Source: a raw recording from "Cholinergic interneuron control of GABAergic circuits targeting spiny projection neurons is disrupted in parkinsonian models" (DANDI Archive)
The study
The authors ask how striatal cholinergic interneurons, which release acetylcholine, influence GABAergic interneurons that regulate spiny projection neurons, and compare healthy mice with mouse models of Parkinson's disease.

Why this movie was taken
It is one of many repeated trials, over several fields, slices and mice, collected to measure electrically evoked acetylcholine release in control and Parkinson's-model mice. This one is a Parkinson's-model mouse (mouse 2, slice 1, field 6, trial 1; keywords list dopamine depletion); it was not chosen for what it shows. A 280 µm sagittal slice of live striatum is imaged by two-photon microscopy with GRAB-ACh3.0, a membrane sensor that brightens when it binds extracellular acetylcholine. Left: fluorescence, fixed contrast. Right: dF/F against the 3 s before the pulse, from -20% (black) to +150% (white), so no change is dark grey. The disc is 50 µm across; corners and central dot are unscanned. The clip runs 0 to 11.56 s, 226 frames, about 0.05 s apart. A single electrical pulse is logged at 4.95 s, from a bipolar electrode outside the field. Frames are smoothed over 3 frames and in space, so timing and fine detail are slightly blurred; fine flicker is photon noise. Motion and bleaching are uncorrected. Any drug in the bath is not stated in the text given.

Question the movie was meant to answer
Does the sensor signal change around the single pulse, and if so when, where, by how much and for how long?

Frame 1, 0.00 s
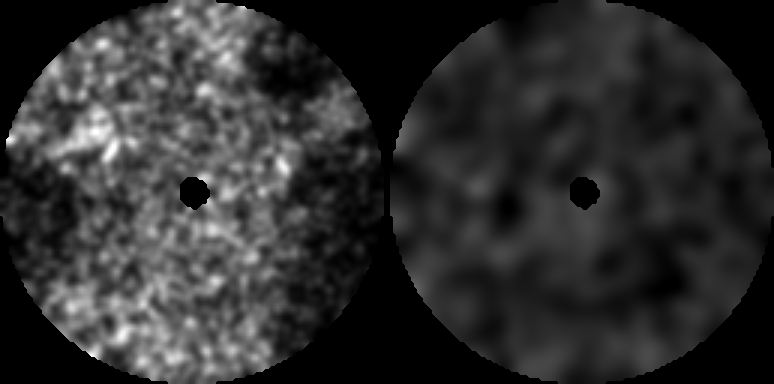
The striatum's acetylcholine comes mainly from cholinergic interneurons, only a percent or two of its neurons but with axons that branch densely through the neuropil. In other slice work these cells fire spontaneously, acetylcholinesterase clears what they release within moments, and muscarinic autoreceptors restrain further release. The transmitter excites several GABAergic interneuron types through nicotinic receptors, and these in turn inhibit spiny projection neurons. Dopamine normally curbs cholinergic interneurons through D2 receptors, so its depletion may alter release. The single pulse should depolarise local axons, cholinergic ones among them, and test how much acetylcholine one near-synchronous volley puts into the extracellular space.

At this moment, almost five seconds before the pulse, the tissue is at rest. Sensor-bearing membranes fill the field as a fine mesh, probably the packed dendrites and axons of expressing cells. The dim patches, roughly 10 µm or more across, are probably unlabelled cell bodies, axon bundles or vessels, which expose little sensor. dF/F sits about 5% above the later reference, in neuropil and dim areas alike, with weak mottling that fits photon noise, so no release event stands out. Such an even excess is more likely unbleached sensor than acetylcholine. Because dF/F is relative, a steady tone would be hidden in the baseline.

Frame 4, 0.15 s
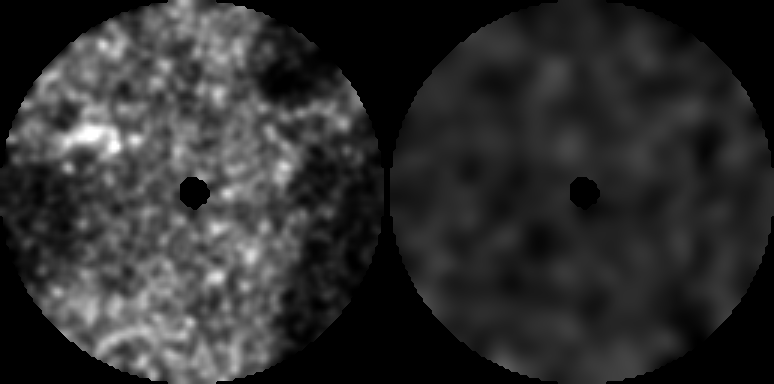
The slice stays at rest, with no detectable change in extracellular acetylcholine over these 0.15 s. The weak dF/F mottles reshuffle between frames and neither grow nor spread from a site, which fits photon noise better than release. The brightest sensor-rich membranes and the dim, sensor-poor patches also keep their places.

Cholinergic interneurons may still be firing here, as they do spontaneously in other slices. Unsynchronised release from scattered varicosities, quickly hydrolysed by acetylcholinesterase, could stay below this noise or merge into a steady tone. The quiet therefore rules out a large, field-wide wave of release at this moment, but not ongoing low-level transmission. The dF/F reference is the 3 s just before the pulse, and the field still sits about 5% above it. Either the sensor has yet to bleach or tone is slightly higher now than it will be then; the evenness of the excess makes bleaching likelier.

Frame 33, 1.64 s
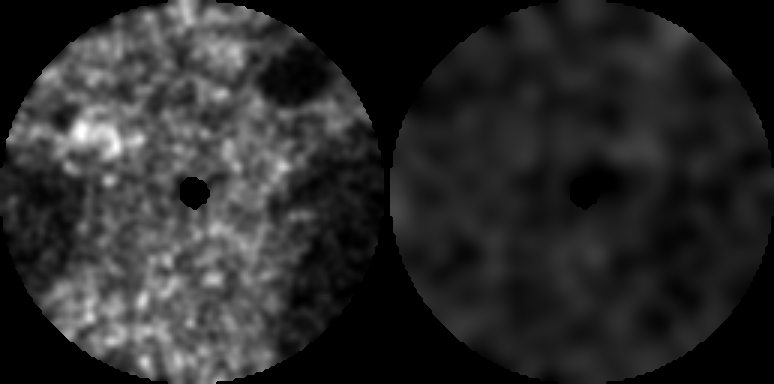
The striatal tissue remains at rest, and 1.5 s of sampling shows no clear acetylcholine transient. GRAB-ACh3.0 in other preparations stays bright for hundreds of milliseconds after a release event, so a large spontaneous synchronous burst here should have lit the neuropil across several consecutive samples. Instead, each faint dF/F patch is replaced by a different pattern by the next sample, including a darker spot beside the unscanned centre. These patches fit noise better than release or clearance.

Field-wide dF/F has meanwhile slid from about 5% to about 0%. Averaged over the field, that is well above the frame-to-frame variation of about 1%. The fall is gradual and shared by the whole tissue, so sensor bleaching is the likeliest cause, though a slow fall in acetylcholine tone would look similar. The bright sensor-rich membranes and the dim bodies keep their positions, so the slice is mechanically stable. Any pauses or bursts in individual cholinergic interneurons would probably go unseen at this sensitivity.

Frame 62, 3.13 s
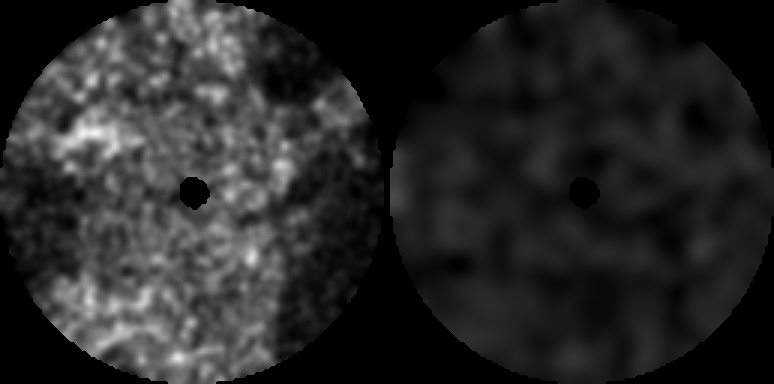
The striatal tissue stays at rest, with no resolvable acetylcholine release over these 1.5 s. A small dF/F brightening beside one sensor-poor patch near 2.4 s does not hold its place or spread, and it is no larger than the mottling elsewhere. Dim patches also give noisier dF/F because their baseline is low, so photon noise explains it better than a burst from a cholinergic varicosity.

The slow decline continues, now to one to three percent below the reference, and it is slowing as bleaching would. From about 1.95 s these samples belong to the 3 s reference itself, so their average must sit near zero; only changes within the window are informative, and this smooth slide is the only one that persists. The bright sensor-rich membranes and dim patches hold position. Spontaneous firing of cholinergic interneurons, if present, is still not synchronous enough to light this neuropil.

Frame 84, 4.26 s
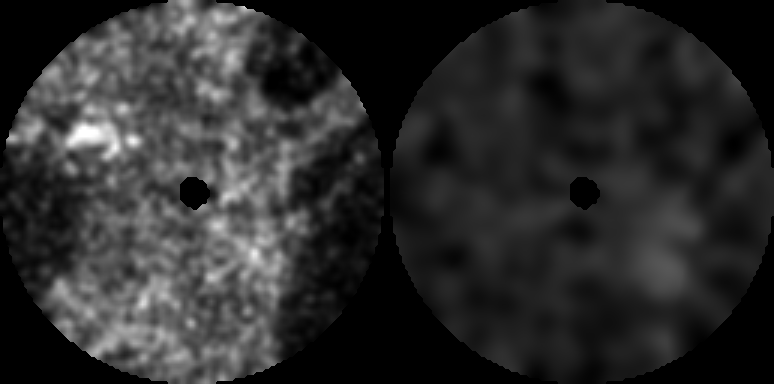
Cholinergic axons begin to release acetylcholine spontaneously, about 0.7 s before the pulse and so not evoked by it. Until 4.21 s dF/F only reshuffled as before. At 4.26 s a patch roughly 10-15 µm across, in sensor-rich neuropil bordering a large dim area, rises to about 30%. It is broader and smoother than earlier mottles, and raw fluorescence there also climbs, so a low baseline does not explain it.

A plausible source is a cluster of varicosities on one cholinergic axon, or a few axons firing together, with acetylcholine spreading a few micrometres before acetylcholinesterase removes it. Elsewhere the neuropil lifts by only about 5 percentage points on average, so this is not yet a field-wide volley. The neuropil's outline does not shift measurably, which argues against movement, though one smoothed sample cannot settle it. True release should hold its place and fade over several following samples. It also falls inside the reference window, so it slightly raises the local baseline.

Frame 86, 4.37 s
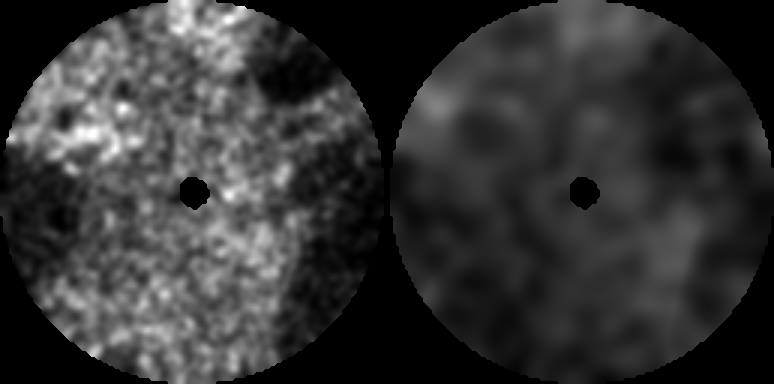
Acetylcholine is now rising at several sites about 0.6 s before the logged pulse, so nearby cholinergic axons are releasing together without stimulation. The patch beside the large dim area persists at about 30% dF/F, stretched along its border. Neuropil beside the brightest sensor-rich structure and another area at the field's edge climb to about 55%, and more than half of the neuropil now exceeds 10%. The second and third areas reach half of their rise roughly 0.06 s after the border patch. Separate patches that rise in turn, while other neuropil stays flat, fit several active varicosity clusters better than diffusion from the first, which would fill the gap continuously.

A tissue or focus shift is a poor alternative: the bright structure gains rather than loses intensity, the dim areas' edges stay where they were, and the rises are not paired with matching losses. The patchiness also excludes a simple change in illumination. One interneuron's branching axon, or several axons recruited within tens of milliseconds, could be the source; three-frame smoothing limits how finely their order can be read.

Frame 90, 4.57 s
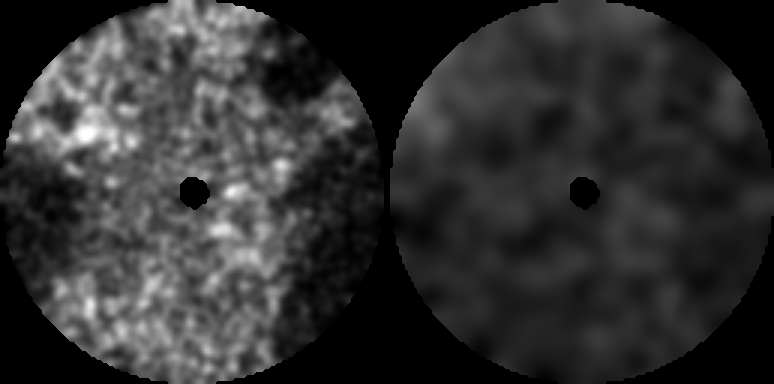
The spontaneous acetylcholine signal is decaying but still well above rest at 4.57 s, about 0.2 s after its peak. The field has lost only about a quarter to a third of its rise, from roughly 15 to 11 percentage points above the level before the event. The area beside the brightest sensor-rich structure holds about 40% dF/F and the one at the field's edge about 28%, while the patch along the large dim area's border, the first to rise, has fallen to about 13%.

A fast rise followed by a smooth fall over hundreds of milliseconds, in the same places, is what released acetylcholine should give as acetylcholinesterase clears it and GRAB-ACh3.0 lets it go. The different pace between patches suggests that release or clearance varies locally. No lateral shift of the tissue accompanies the decay. This strengthens the case for co-release from several varicosity clusters at 4.26 and 4.37 s. With about 0.4 s left before the pulse, the neuropil has therefore not returned to baseline.

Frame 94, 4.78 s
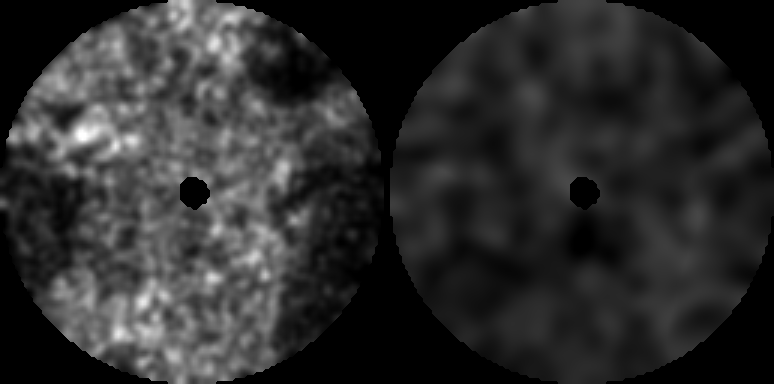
The neuropil has nearly recovered from the spontaneous release about 0.17 s before the logged pulse, but a tail remains. Field-wide dF/F is about 3%, which is still some 6 percentage points above its level just before the event. The remnant is strongest where the event was strongest, near 20% at 4.73 s beside the bright sensor-rich structure and at the field's edge. The smaller mottles, including a dip next to the unscanned centre, are no larger than those seen throughout the baseline.

This smooth decay over about half a second fits acetylcholine clearance and sensor unbinding, and supports real release at 4.26-4.57 s. Some cholinergic varicosities may therefore meet the pulse only half a second after releasing, perhaps with fewer ready vesicles or with muscarinic autoreceptors engaged. Steady tone and low-level firing remain invisible here. An evoked response should appear as a second, abrupt rise on top of this tail, not necessarily in the same patches.

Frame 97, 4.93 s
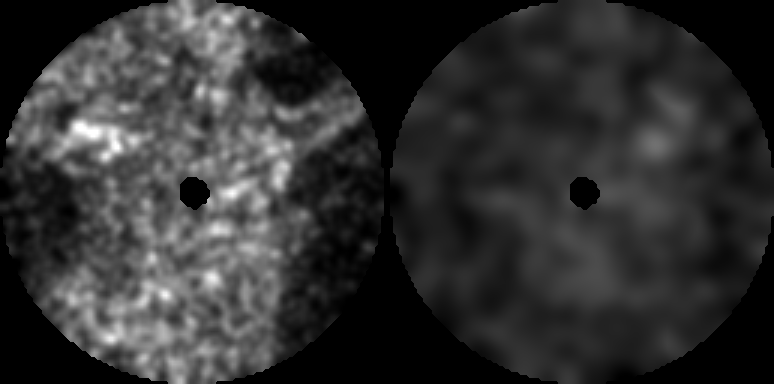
Cholinergic axons begin their evoked release. From 4.78 to 4.88 s the tail of the spontaneous event settles at 2-3% dF/F, then at 4.93 s the field jumps to about 7-8%. The lift reaches 10-25% through much of the central neuropil, with a stronger patch of roughly 35-50% between the two dim areas. Although this label is just before the logged pulse, smoothing over three frames mixes in the following sample, taken after it, so the rise need not be spontaneous.

The pulse has probably fired many cholinergic axons almost together, and acetylcholine from scattered varicosities is beginning to bind the sensor. The strongest patch lies in neuropil that stayed flat at 4.37 s, so this is a new release and not a rebound of the earlier event. The spread through sensor-rich neuropil fits a volley recruiting a different and wider set of varicosities. A rise that keeps growing in the next samples would confirm it.

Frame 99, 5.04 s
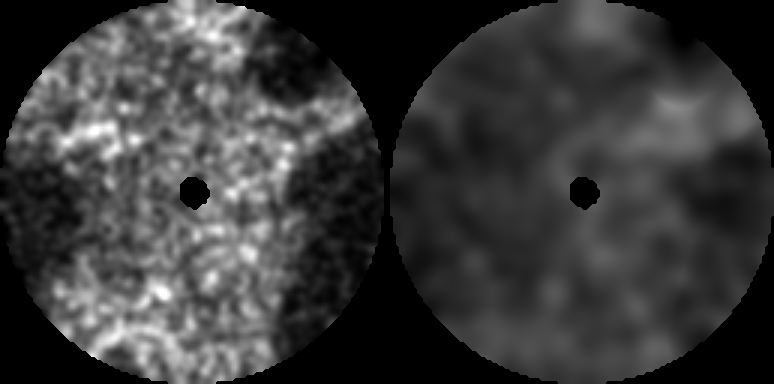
Cholinergic axons have released acetylcholine in response to the pulse. Within about 0.09 s of it, the lift at 4.93 s has become field-wide: the neuropil's median dF/F is about 18%, four fifths of it exceeds 10%, and most lies between about 6 and 36%. The strand between the two dim areas climbs to about 60%, with its two separate patches merging. This abrupt spread fits a near-synchronous volley from many varicosities, with GRAB-ACh3.0 filling as acetylcholine binds.

The dim areas stay near zero, probably because they hold little sensor or few release sites, and this argues against a general brightness artefact. The tissue does not measurably shift, so movement is unlikely to explain the rise. Its pattern differs from the spontaneous event: the strand and lower neuropil, silent then, respond now, while areas that released half a second earlier add less to the level they already had. That could be vesicle depletion, autoreceptor restraint, or simply a different set of axons within reach of the electrode.

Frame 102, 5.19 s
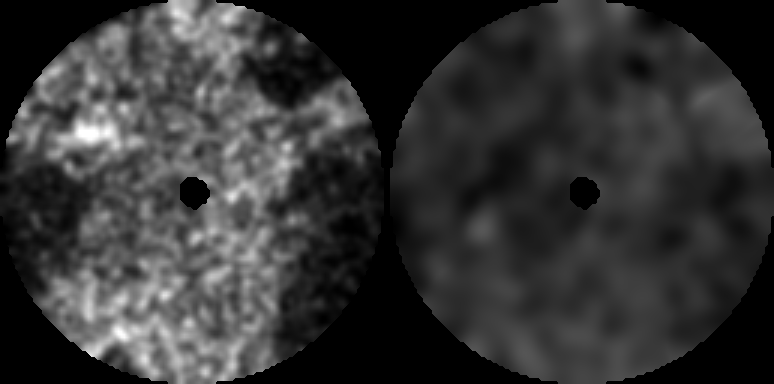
The evoked acetylcholine signal is decaying about 0.24 s after the pulse, as a single brief volley should. Median dF/F in the neuropil has fallen from 18% to about 12%. At 5.09 s the strand between the dim areas still stands near 50%, but by 5.19 s most of it has fallen to about 20%, leaving about 30% toward the field's edge. The lower neuropil fades more slowly and keeps a lift of about 15-25%.

Acetylcholinesterase hydrolyses what was released while the sensor unbinds it, so the fluorescence follows the slower of the two. In slices, blocking the enzyme lengthens GRAB-ACh3.0 transients after one pulse (PMC13449880), so hydrolysis helps set this decay. The pace resembles that of the spontaneous event and needs no movement to explain it; outlines of the dim areas hold. The slower fade in the lower neuropil could mean later or continuing release there, or slower local clearance.

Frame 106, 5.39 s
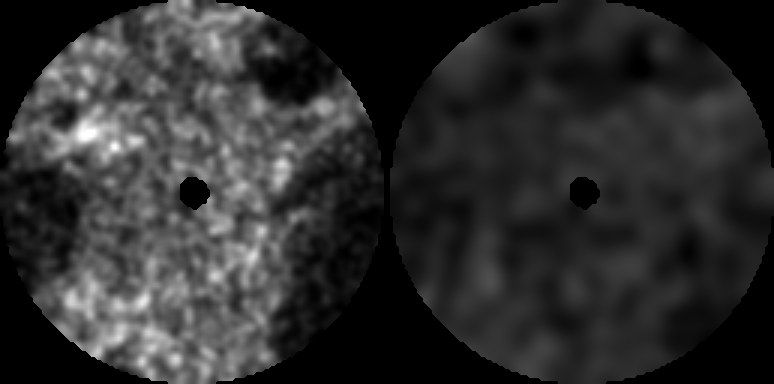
The extracellular acetylcholine signal is fading but not gone 0.44 s after the pulse. Field-wide dF/F is still about 4-5%, and more than a quarter of the neuropil exceeds 10%, compared with a few percent of it just before the spontaneous event. The lower neuropil thins out between 5.24 and 5.34 s, and the strand between the two dim areas, near 60% at its peak, is down to about 15%.

Roughly a third of the evoked rise remains about 0.35 s after the peak, so the time constant is close to 0.4 s. That fits one volley from cholinergic axons cleared by acetylcholinesterase and reported through the sensor's own unbinding, without continuing release across the field. The decay is smooth and shared by most of the responding neuropil, whereas a tissue shift would leave paired bright and dark edges. Nothing here shows whether dopamine depletion altered release.

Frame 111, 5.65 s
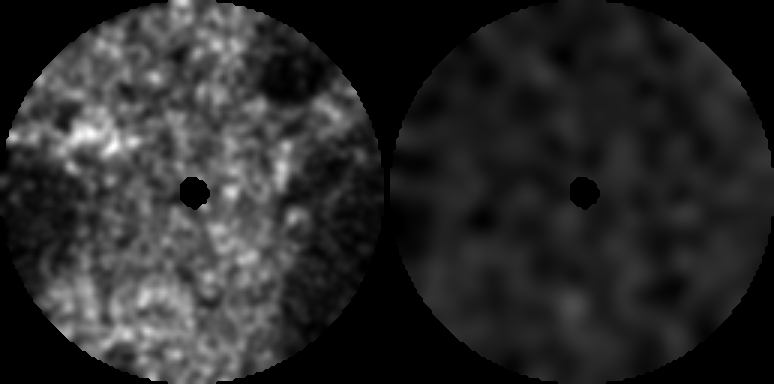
The evoked acetylcholine signal is in its last tail 0.7 s after the pulse. Field-wide dF/F reaches about 0% at 5.65 s, yet the slow downward drift of the baseline means that a few percent, perhaps a fifth of the peak, is still present. A faint dF/F streak of perhaps 15-20%, in neuropil beside one of the large dim areas, persists to about 5.50 s, then thins and breaks up by 5.60 s. It is no stronger than earlier mottling, so noise explains it at least as well as late release.

The lift in the lower neuropil has also gone, leaving a smooth, shared decline. Acetylcholinesterase has probably removed most of the volley, with the remainder reflecting slow sensor unbinding or residual transmitter. No second wave appears, so there is no sign of synchronous rebound firing so far. The field looks darker than at 5.39 s because the transient is ending, not because tone is known to have dropped.

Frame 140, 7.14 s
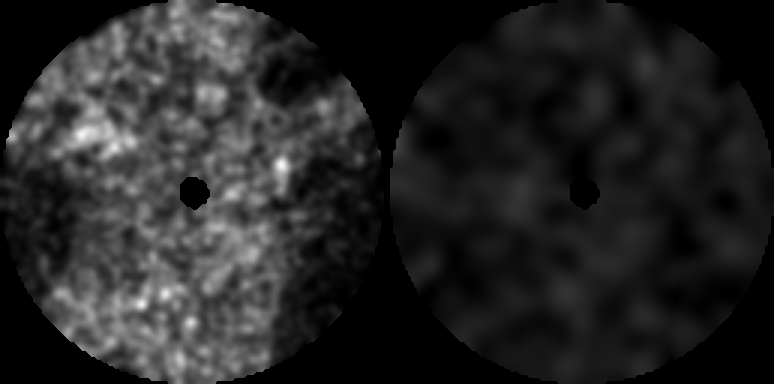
The last of the evoked acetylcholine signal disappears by about 6.3 s, and the striatal tissue is then at rest to 7.14 s, about 2.2 s after the pulse, with no late or second release. The dF/F mottles re-form in new places at each sample, and none persists or spreads. These samples are 0.2-0.26 s apart, but the sensor's decay of several hundred milliseconds should carry a large release across such gaps, so synchronous rebound firing of cholinergic interneurons looks unlikely here. Scattered firing would still be missed.

The neuropil now sits about 5% below the pre-pulse reference. The baseline was already sliding before the pulse, and one smooth decline joins the two periods, so bleaching explains most of it; the reference was also raised slightly by the spontaneous event inside it. A small fall in tone is possible, for example if autoreceptors or a pause slowed cholinergic firing, but nothing requires it. The bright sensor-rich structure changes outline only at the level of photon noise.

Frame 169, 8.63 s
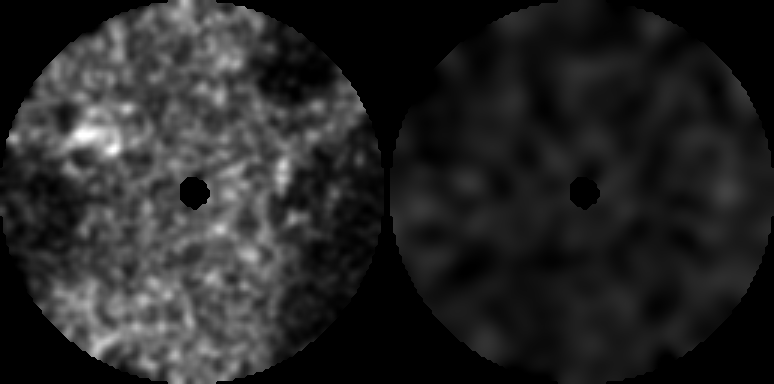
The striatal neuropil remains at rest to 8.63 s, 3.7 s after the pulse, with no delayed acetylcholine release that can be resolved. A faint dF/F streak at 7.91 s, beside one of the large dim areas, is gone by the next sample, and the other mottles likewise fail to persist or spread. This makes late, synchronous rebound firing of cholinergic interneurons still less likely, though independent firing could continue unseen.

The dip of about 5% noted at 7.14 s neither clearly deepens nor recovers. A pause in cholinergic firing seconds after one pulse would be expected to end and let tone return, since in other work such pauses usually last about a second or less. A plateau without recovery therefore favours bleaching that has levelled off, without excluding a small lasting fall in tone. The bright sensor-rich structure keeps its place around a small dark core present throughout, so the tissue appears stable.

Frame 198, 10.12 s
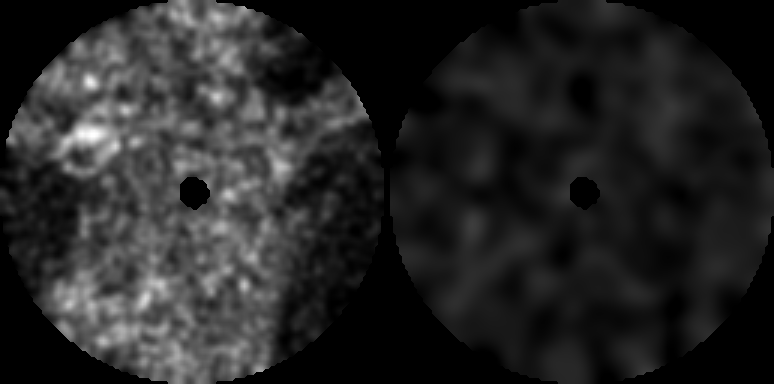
The striatal neuropil stays at rest to 10.12 s, 5.2 s after the pulse, with no late acetylcholine release that can be resolved. A faint dF/F lift at the field's edge at 9.35 s and a short streak near a dim area at 9.86 s are each gone by the next sample, faster than the decay of the two earlier releases. The dip of about 5% since 7.14 s still neither deepens nor clearly recovers, which again favours bleaching that has levelled off over a pause in cholinergic firing.

At 10.12 s the bright sensor-rich structure looks like a loop around a small dark core. It is probably membrane around an unlabelled profile, and the core is present throughout, so the changing outline is mostly photon noise and not the slice moving. Five seconds of quiet after the volley suggest that the synchronous discharge at 4.26 s was an occasional event, not a regular rhythm at this site, although so short a record cannot give its rate.

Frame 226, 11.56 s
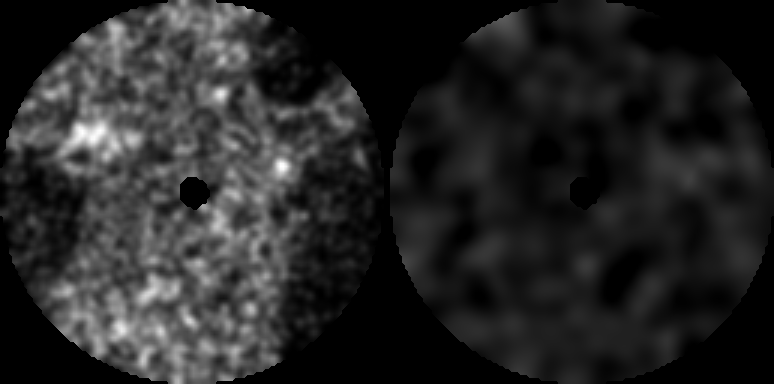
The striatal neuropil ends the recording at rest, 6.6 s after the pulse, with no late acetylcholine release that can be resolved. A faint dF/F lift over one large dim area at 10.38 s is gone by 10.58 s, and the patch at the field's edge at 11.56 s is a single sample, stronger perhaps because the last frame has fewer neighbours to smooth with. The dip of about 5% since 7.14 s remains without clear recovery, so levelled-off bleaching is still likelier than a pause in cholinergic firing.

Over the whole trial, cholinergic axons released synchronously twice. A patchy spontaneous event rose from 4.26 s to about 11% across the field at 4.37 s, and the pulse then evoked a wider release that peaked near 5.04 s at a median of about 18% in the neuropil and faded with a time constant near 0.4 s. The two patterns differ in place and share a fast rise and a smooth decay, as release cleared by acetylcholinesterase should. Repeated trials and control slices would be needed to link the size of this response to dopamine depletion.

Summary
Striatal cholinergic interneurons release acetylcholine from densely branching axons. In other work acetylcholinesterase clears it quickly and muscarinic autoreceptors limit further release. Dopamine normally restrains these cells through D2 receptors, so its loss may alter release. Here GRAB-ACh3.0 on neuropil membranes reported two release events. From 0 to 4.21 s no acetylcholine transient stood out, while the baseline slid by several percent, probably through bleaching; steady tone would be hidden. From 4.26 s, before the pulse, cholinergic axons released spontaneously: patches reached about 30-55% dF/F, the field averaged about 11% at 4.37 s, and some 6 percentage points remained at 4.78 s. The pulse (4.95 s) then evoked a wider release: the neuropil's median dF/F reached about 18% at 5.04 s, with about 60% in a strand between two dim areas. It halved in about 0.2 s, was near a third at 5.39 s and disappeared by about 6.3 s. No later release was resolved to 11.56 s, when dF/F sat about 5% below the reference. The tissue did not measurably shift during either event, so movement is an unlikely cause.

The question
The movie answers yes. The sensor signal jumps at the pulse, with half of the rise at about 4.95 s, peaks near 5.04 s and decays with a time constant near 0.4 s, leaving a tail to about 6.3 s. It covers about four fifths of the neuropil at more than 10% dF/F, most of it between 6 and 36%, while the dim areas stay near zero. The net gain over the pre-pulse level is about 16 percentage points, because a spontaneous release at 4.26-4.88 s had not fully decayed. Timing, breadth and shape match evoked release in other trials of the study, though this response is smaller than the five compared. That it is acetylcholine rests on the sensor; no blocker is shown. One trial cannot show any effect of dopamine depletion.

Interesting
1. Patches brighten from 4.26 s, 0.7 s before the pulse, in a different pattern from the evoked response. Spontaneous synchronous release from one branching axon or several axons is likely; confidence is fairly high. Another trial of this mouse shows a smaller patchy rise at a similar time before its pulse, so chance should be tested against an unlogged trigger. Long unstimulated recordings, with tetrodotoxin or a nicotinic blocker, would show whether firing and network coupling drive it.

2. Areas most active in the spontaneous event gained least from the pulse (about 9 percentage points against 24 in the least active). Depleted vesicles, autoreceptor restraint or simply different axons could explain this. Confidence is low, since the same subtraction carries noise. Triggering the pulse at set delays after spontaneous events would test it. Muscarinic block would need an independent readout of release, because scopolamine blocks this sensor (PMC10579353).

3. The evoked peak is small: field averages of about 68-125% occur in the five other trials compared, control and Parkinson's-model. Distance from the electrode, few cholinergic axons in the field, or the preceding release are candidates. Confidence in any one is low. Repeating trials in this field, and varying pulse strength, would separate them.

